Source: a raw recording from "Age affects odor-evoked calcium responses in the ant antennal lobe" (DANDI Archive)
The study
The authors image odour responses in living clonal raider ants (Ooceraea biroi, clonal line B) of about two weeks (nurse-like) or two months (forager-like), to ask whether odour coding differs with age. Ants received five general odorants, two alarm pheromones, or paraffin oil solvent; odorants were at 3% or 48%.

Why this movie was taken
It is one trial of that collection, not chosen for what it shows and possibly uneventful. A 61-day-old worker is given 3% isopropanol, a general odorant, triggered from 2.4 to 7.4 s. GCaMP6s (brighter when calcium rises) is in Orco-positive olfactory sensory neurons, whose axons end in the glomeruli. Right antennal lobe, two-photon; up is lateral, right anterior, though the picture may be rotated or mirrored. Top: mean of 4 planes 25-70 µm deep; bottom: 85-130 µm, with separate contrast. Left: fluorescence; right: dF/F against the first 3 volumes (dark grey no change, brighter a rise, black a fall). 40 volumes, 1.21 s apart, 0-47.18 s; 0.385 µm per pixel. Planes were aligned in x and y only; depth motion can cause flicker or mottling, and bleaching slow dimming. Glomeruli outside these planes are missed.

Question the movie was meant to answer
Does fluorescence in the antennal lobe change around the isopropanol stimulus, and if so where, when and for how long?

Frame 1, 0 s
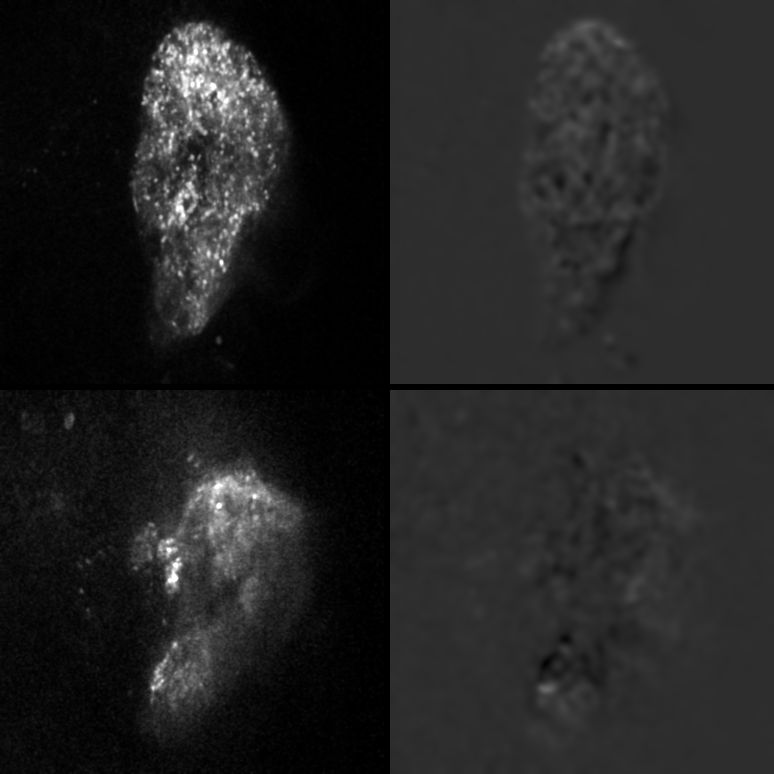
The Orco-positive olfactory sensory neurons are at rest, about 2.4 s before the isopropanol trigger. Their cell bodies sit in the antenna, and what is filmed here is their axon terminals in the antennal lobe, the first relay for smell. Odorant receptors paired with Orco form ligand-gated cation channels. Binding depolarises the neuron, spikes travel to the terminals, and calcium entering there drives transmitter release onto projection neurons and local interneurons, which carry no label. In ants and other insects, axons sharing a receptor generally converge on the same glomerulus, so an odour should appear as calcium rises in particular glomeruli; the clonal raider ant has roughly 500 of them.

The superficial planes pass through a densely innervated, tapering lobe whose fine bright puncta are probably axons and terminals with resting GCaMP6s signal. Deeper, the labelled neuropil splits into a large lateral mass and a smaller medial one, with a bright cluster at the posterior edge that may be incoming axons or strongly labelled terminals.

No glomerulus stands out as active. The dF/F is near zero, as expected for a volume within its own baseline, and the paired light and dark mottling in the deep medial neuropil fits slight tissue movement better than calcium. The test is whether isopropanol at 3% recruits any glomeruli.

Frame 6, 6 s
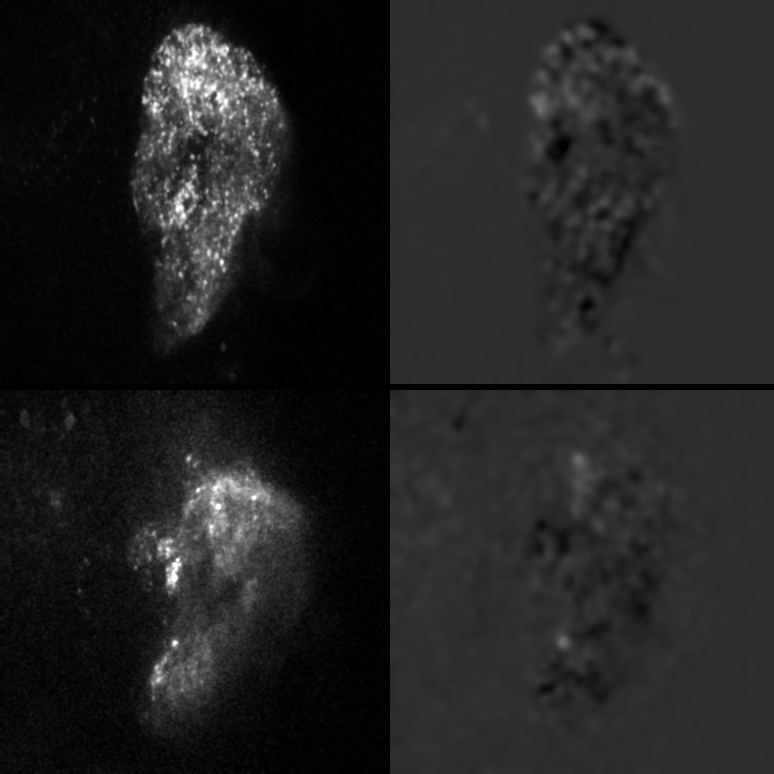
The sensory terminals show no convincing calcium rise to isopropanol about 3.6 s after the trigger. GCaMP6s rises within a fraction of a second of sustained firing, so strongly driven glomeruli in these planes should already be visible, unless the odour reached the antenna late. Instead, dF/F mixes small rises and falls. The superficial lobe shifted briefly at 1 s, before the odour, its interior dimming as its anterior-medial margin brightened. That volume is part of the baseline, which exaggerates the margin's later darkening.

One loss behaves differently. Near the superficial lobe's posterolateral edge, a compact patch that was bright at rest is now about 25% dimmer than at 0 s, while the lobe as a whole has lost about 4%. Reduced resting firing could do this, but the patch was already about 14% down at 2.4 s, so the odour is not clearly its cause.

Deeper, a small spot at the lateral tip and a punctum on the medial mass have stayed slightly brighter since about 2 s. Weak calcium entry is possible, though puncta shifting into focus would look similar. A real response should persist or grow, then decay after 7.4 s.

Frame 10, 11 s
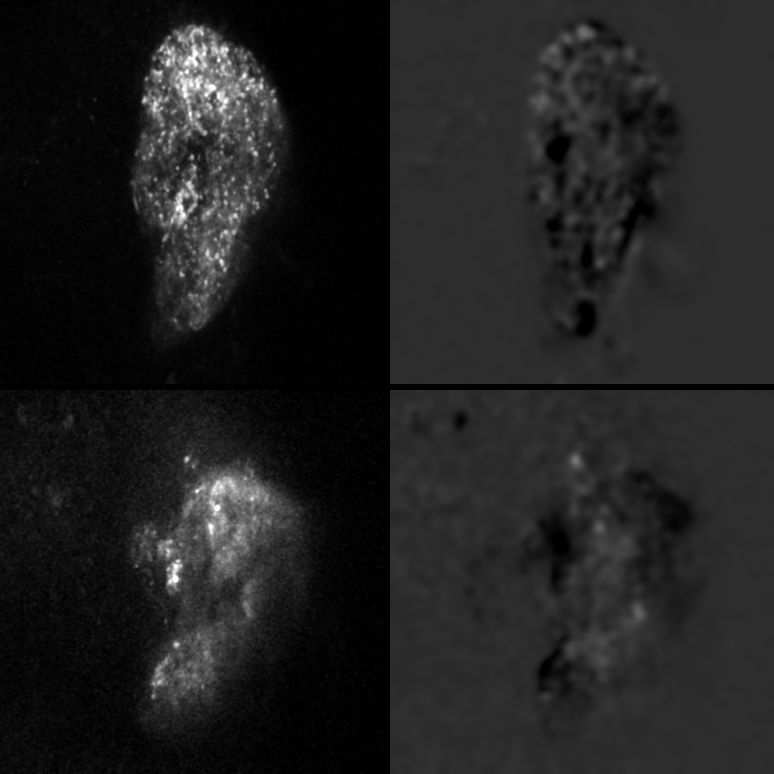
The sensory terminals still show no clear odour-driven calcium rise, either late in the isopropanol pulse or nearly 4 s after it ended. At 11 s the central deep neuropil brightens, down to the medial mass, with a small focus at its anterior side. Delayed calcium entry could do this, but the anterolateral edge and posteromedial margin darken in the same volume, and a pair of labelled structures outside the lobe fade too. Tissue moving in depth explains these together, and the rise was barely present one volume earlier. The deep posterior cluster began dimming by about 7 s, so that one shift does not explain its whole loss.

In the superficial lobe, the anteromedial margin and medial tip flicker or fade along edges, as drift would cause. The compact posterolateral patch instead falls steadily, to nearly 40% below 0 s at 11 s, while the lobe overall has lost under 10%. It spans about 9 µm, as one small glomerulus might, so lower resting calcium in one set of terminals is a real possibility. Whether the odour, the air stream or something else drives it is not shown.

Both deep candidates weaken: the medial punctum flickers and is gone by 11 s, while the lateral spot persists without a clear decay after odour offset.

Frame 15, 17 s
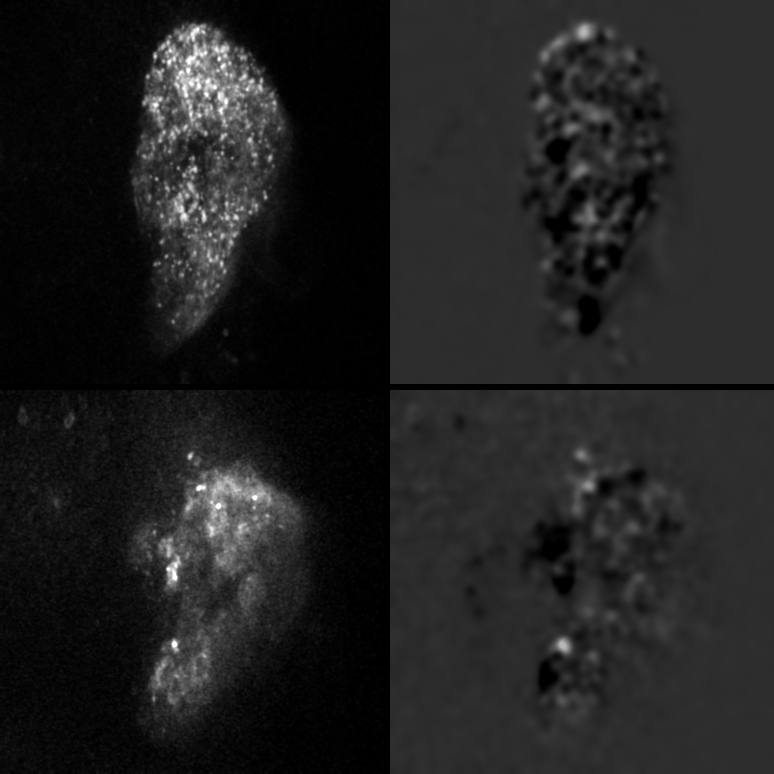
The sensory terminals still show no convincing odour-driven rise nearly 10 s after isopropanol ended; the lobe appears to rock between positions in depth. The anteromedial edge of the superficial lobe darkens as a continuous strip at 12 and 15 s, but breaks up at 13 and again at 16-17 s. By 17 s the medial tip reaches farther and the bright ring in the posterior neuropil is less distinct, so different terminals are in focus. Muscle activity or haemolymph pulsation could drive this.

The deep rise of 11 s fades unevenly. Its band toward the medial mass is gone by 12-13 s, whereas the part in the lateral mass weakens over several volumes, so its speed alone does not exclude calcium. The displaced pattern at the lobe's edges outlasts 11 s too, which keeps movement the better explanation. The punctum on the medial mass returns at 13 s, weakens, then peaks at 17 s as other sharp puncta emerge in the lateral mass, again as refocusing would produce.

The superficial posterolateral patch ignores this rocking. It reaches about 45% below 0 s by 15-16 s and stays there while its surroundings flicker. Drift explains that poorly, and overall bleaching is far smaller, so lower resting calcium in those terminals is more likely.

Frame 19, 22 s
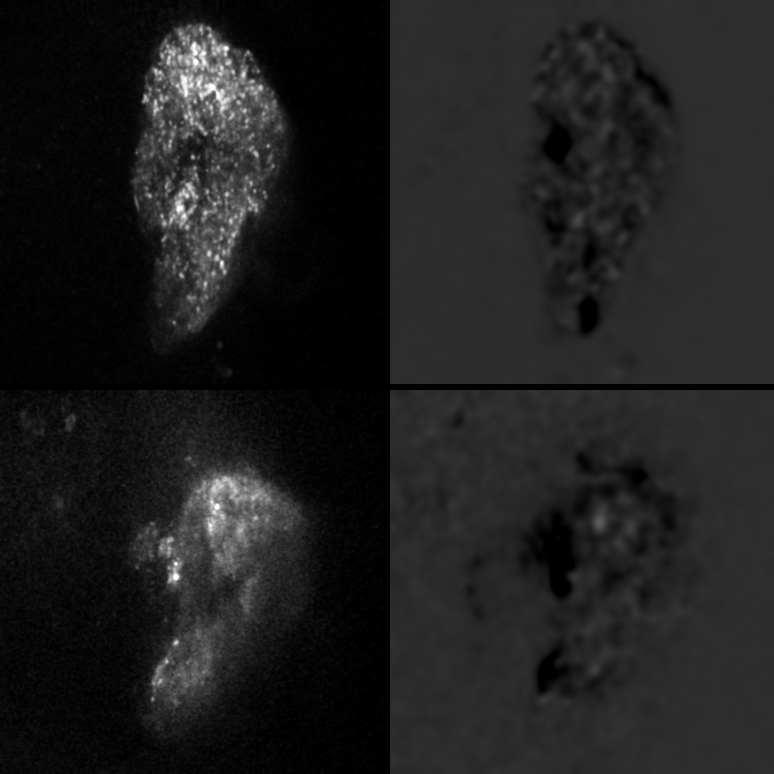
The sensory terminals still show no odour-driven rise about 15 s after isopropanol ended; the lobe holds one depth for several seconds, then shifts abruptly. From 17 to 21 s the punctum on the medial mass and a short chain of puncta at the posterolateral edge of the lateral mass stay bright. By 22 s all have vanished together, while the fine mottling across the superficial lobe flattens. Terminals in separate regions would hardly unload calcium in the same single volume, so the tissue probably moved. The superficial pattern is again closer to that at 0 s, but the deep edges darken as they did at 11-12 s, so the return is not exact. The lateral spot, probably the candidate followed since about 2 s, is lost too, which argues against a lasting response there.

The superficial posterolateral patch keeps its loss through this shift, at about 42% below 0 s, with the lobe nearer its starting position. Position therefore does not explain it, and bleaching of the whole lobe is several times smaller. Reduced resting calcium in those terminals is the best reading, with purely local bleaching less likely. The medial tip and deep posterior cluster also stay low, but they lie at edges, so residual displacement may contribute. A new dark strip along the notched superficial anterolateral edge fits incomplete return.

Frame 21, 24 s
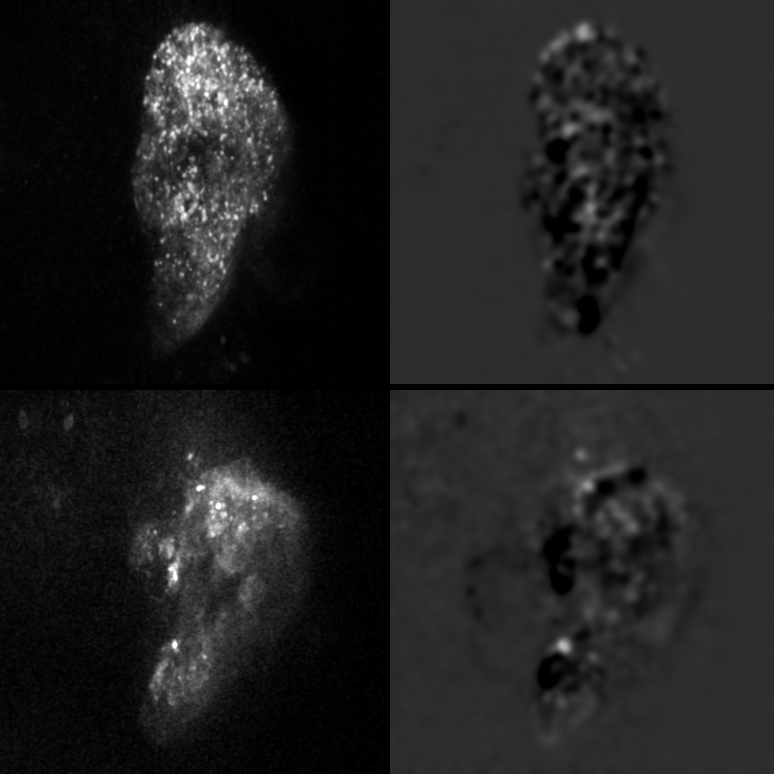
The sensory terminals show no sign of a delayed odour-driven rise about 17 s after isopropanol ended; the lobe has moved back toward the depth it held from 17 to 21 s. The punctum on the medial mass and the short posterolateral chain return together at 23 s and persist at 24 s. One of the chain's puncta lies just outside the main neuropil. The same spots reappearing as a set fits labelled structures re-entering focus better than glomeruli firing again without odour.

The superficial neuropil follows at 24 s, when its mottling coarsens, its posterior ring blurs and its lateral tip brightens. If each volume is scanned from the surface down, a movement partway through would reach the deep planes one volume sooner.

The fringe of the superficial posterolateral loss shrinks with this move, but its core stays about 40% below 0 s. The core therefore does not depend on depth, which supports lower resting calcium there. The deep posterior loss breaks up, so depth contributes more to that one.

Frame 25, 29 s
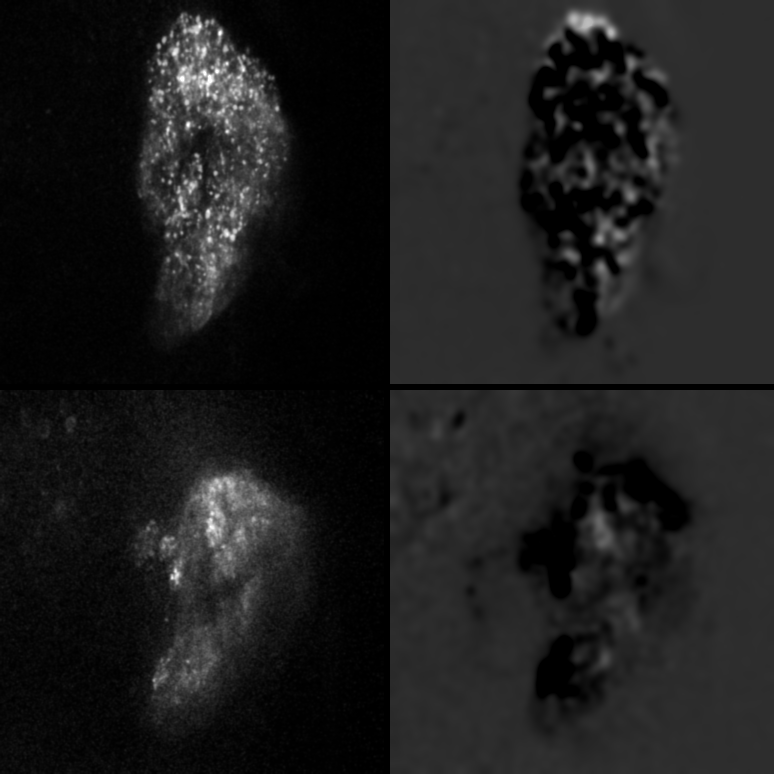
The sensory terminals still show no odour response nearly 22 s after isopropanol ended; instead the lobe makes its largest movement so far. From 24 to 27 s it holds fairly steady, with the medial punctum and the posterolateral chain staying bright. The chain and the area around it strengthen slightly, as they would if edging further into focus.

At 28 s these deep puncta fade while most superficial mottling persists. At 29 s the superficial pattern breaks up, with dense losses inside the lobe and a bright cap where its lateral end now extends further. The medial end retracts and a central cleft appears. Suppressed firing would not redraw the outline, and the small bodies outside the lobe change form too. Deep change again leads superficial change, supporting movement partway through a surface-down scan.

The deep losses now span the lateral edge, posterior cluster and posterior medial mass. They repeat, more strongly, the pattern of 11-12 and 22 s, so the lobe has probably slid further along the same path rather than to an unrelated position. Muscle contraction could pull it.

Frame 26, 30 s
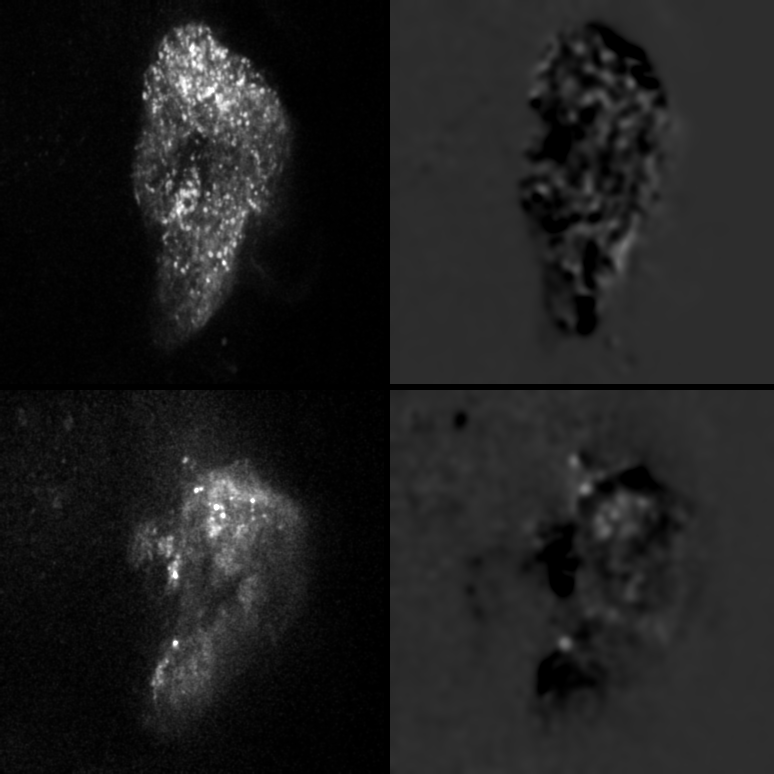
The sensory terminals still show no odour response nearly 23 s after isopropanol ended; the lobe has come much of the way back from its large excursion within about one volume, further in the deep planes than in the superficial ones. The bright lateral cap disappears, the dense superficial losses thin to fine mottling, and the posterior ring is distinct again, though the anterolateral outline is notched. Terminals silenced and then reactivated across the lobe would not also restore its shape, so brief tissue displacement, perhaps a muscle twitch, remains the best explanation.

Deeper, the medial punctum and the posterolateral puncta reappear, joined by other sharp spots across the lateral mass, where dF/F rises modestly. Such a rise could be calcium, but its arrival with a whole set of puncta favours refocusing.

A distinct ring and dark superficial anterolateral strip alongside bright deep puncta resemble 23 s, so the lobe may again be shifting partway through the scan. The deep posterior and posteromedial losses shrink but persist, so the return is incomplete or some bleaching contributes.

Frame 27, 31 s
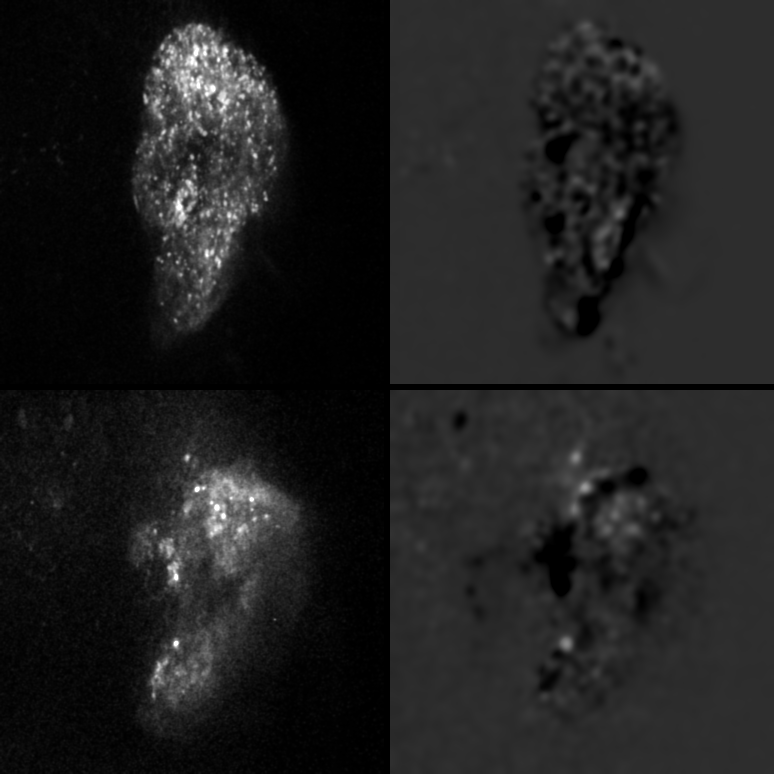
The sensory terminals still show no odour response nearly 24 s after isopropanol ended; the superficial lobe is now catching up with the deep planes. Along its anteromedial margin, a bright rim at 30 s becomes a dark strip with a rise just inside it, while the anterolateral dark strip breaks into small specks. Opposite changes on neighbouring edges within one volume fit the neuropil boundary shifting better than terminals gaining or losing calcium. The posterior ring blurs too, as it did at 24 s.

Deeper, the medial punctum and posterolateral chain hold steady. Deep planes leading superficial ones by a volume repeats the 23-24 s sequence, strengthening the idea of movement partway through a surface-down scan.

The posteromedial loss shrinks sharply, so it was mostly displacement rather than bleaching. The deep posterior cluster and superficial medial tip remain low, so incomplete return, bleaching or reduced resting calcium cannot be separated there. The modest rise in the deep lateral mass persists without growing.

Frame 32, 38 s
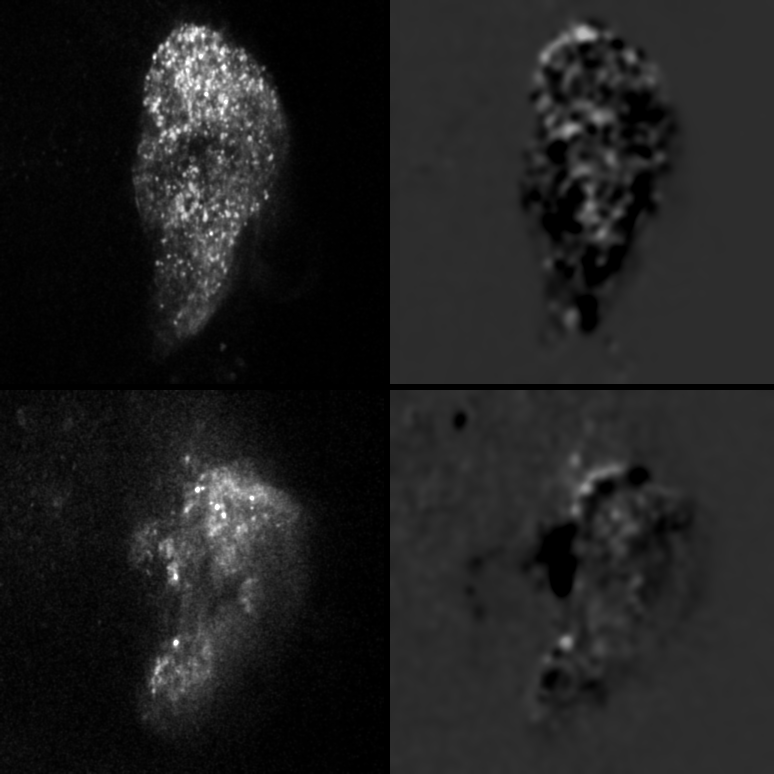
The sensory terminals still show no odour response about 30 s after isopropanol ended; the lobe shifts in small steps rather than jumping. The superficial mottling coarsens to 34 s, eases back at 35 s, then deepens to its strongest of this interval at 38 s. The lateral end keeps a thin bright rim, the anteromedial loss widens and the posterior ring fades, much as at 17 and 24 s. The deep puncta lost in the 29 s excursion stay in focus, so this is more likely a swing to the other side of the resting position than a milder version of that excursion. Scattered rises inside the lobe strengthen together with neighbouring falls, unlike a glomerulus filling with calcium.

Deeper, the medial punctum stays bright, but the posterolateral chain's outermost spot dims as a narrow bright arc forms along the lateral mass's edge, fitting a shifted boundary. The modest rise in the lateral mass becomes weaker and more diffuse. The posterior cluster stays low through these shifts, so bleaching or reduced resting calcium may add to displacement there. The superficial posterolateral patch likewise holds its loss, near 40%.

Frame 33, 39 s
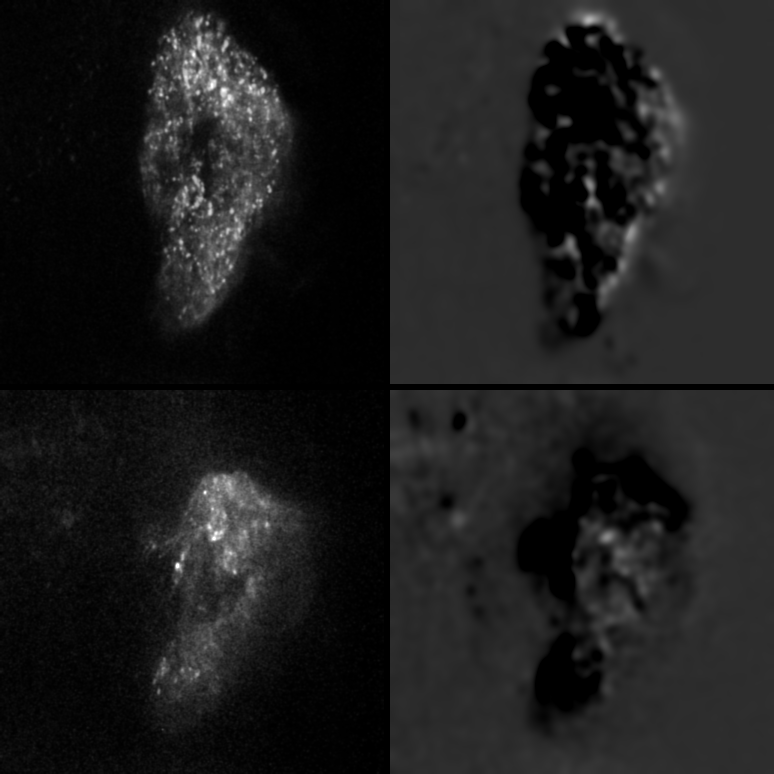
The sensory terminals still show no odour response about 32 s after isopropanol ended; the lobe makes a second large movement, much like the one at 29 s. In the superficial planes, the lateral end extends and narrows, a central hollow opens, and dense losses fill the lateral and posterior neuropil as the anteromedial margin switches from loss to a bright rim. The movement is complete within one volume, and a fainter version of the same dimming with a bright anteromedial rim was present at 1 s, before any odour. Its recurrence suggests repeated muscle contraction, though no muscle is visible.

Deeper, the medial punctum and posterolateral chain vanish, the medial mass darkens, and fine strands, possibly axons, appear beside the posterior cluster. The central lateral mass brightens while its edges darken, much as at 11 s. That pattern returning so long after the odour further weakens delayed calcium entry as the explanation for 11 s.

The posterior ring is sharp in this displaced lobe, so it spans more than one depth and its sharpness alone does not mark the starting position.

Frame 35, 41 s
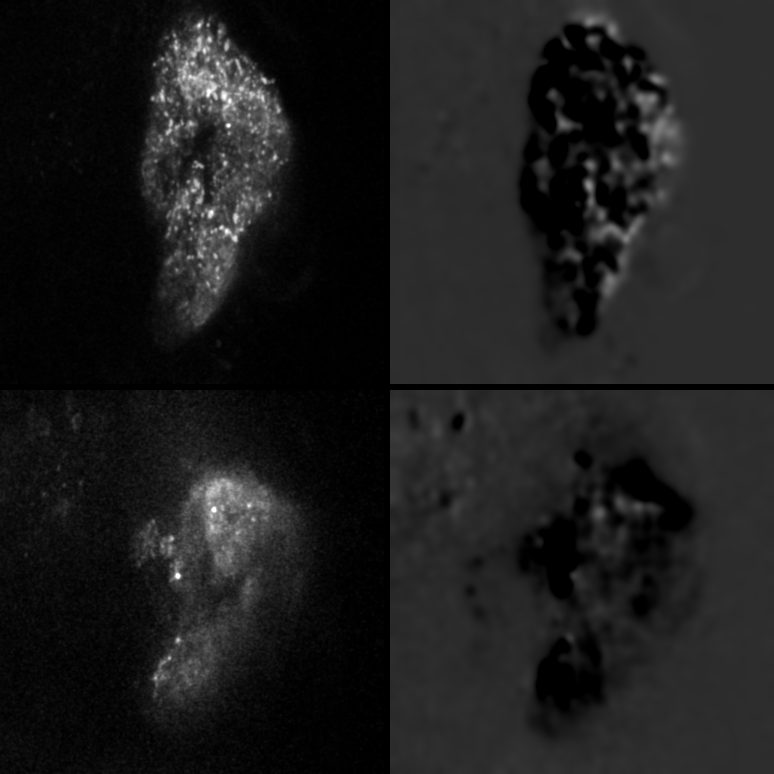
The sensory terminals still show no odour response nearly 34 s after isopropanol ended; the lobe stays displaced for longer than at 29 s and only begins to recover. At 40 s the superficial losses become denser and the anteromedial rim brightens, so the lobe is still sliding. By 41 s that rim weakens, the losses break up and many puncta look streaked, probably because the tissue moved between the planes averaged here. A sustained contraction or slow relaxation could hold the lobe this way, but the driver is not visible.

Deeper, the central rise fades stepwise over about 2 s. Calcium clearance could take that long, but the posterior and medial losses shrink as it fades, which fits the neuropil moving back. The posterior cluster regains distinct puncta, so displacement explains its extra loss during this excursion. It has still not recovered even to its 38 s level, so what lies behind its longer decline stays open. The anterolateral loss persists, so the return is incomplete.

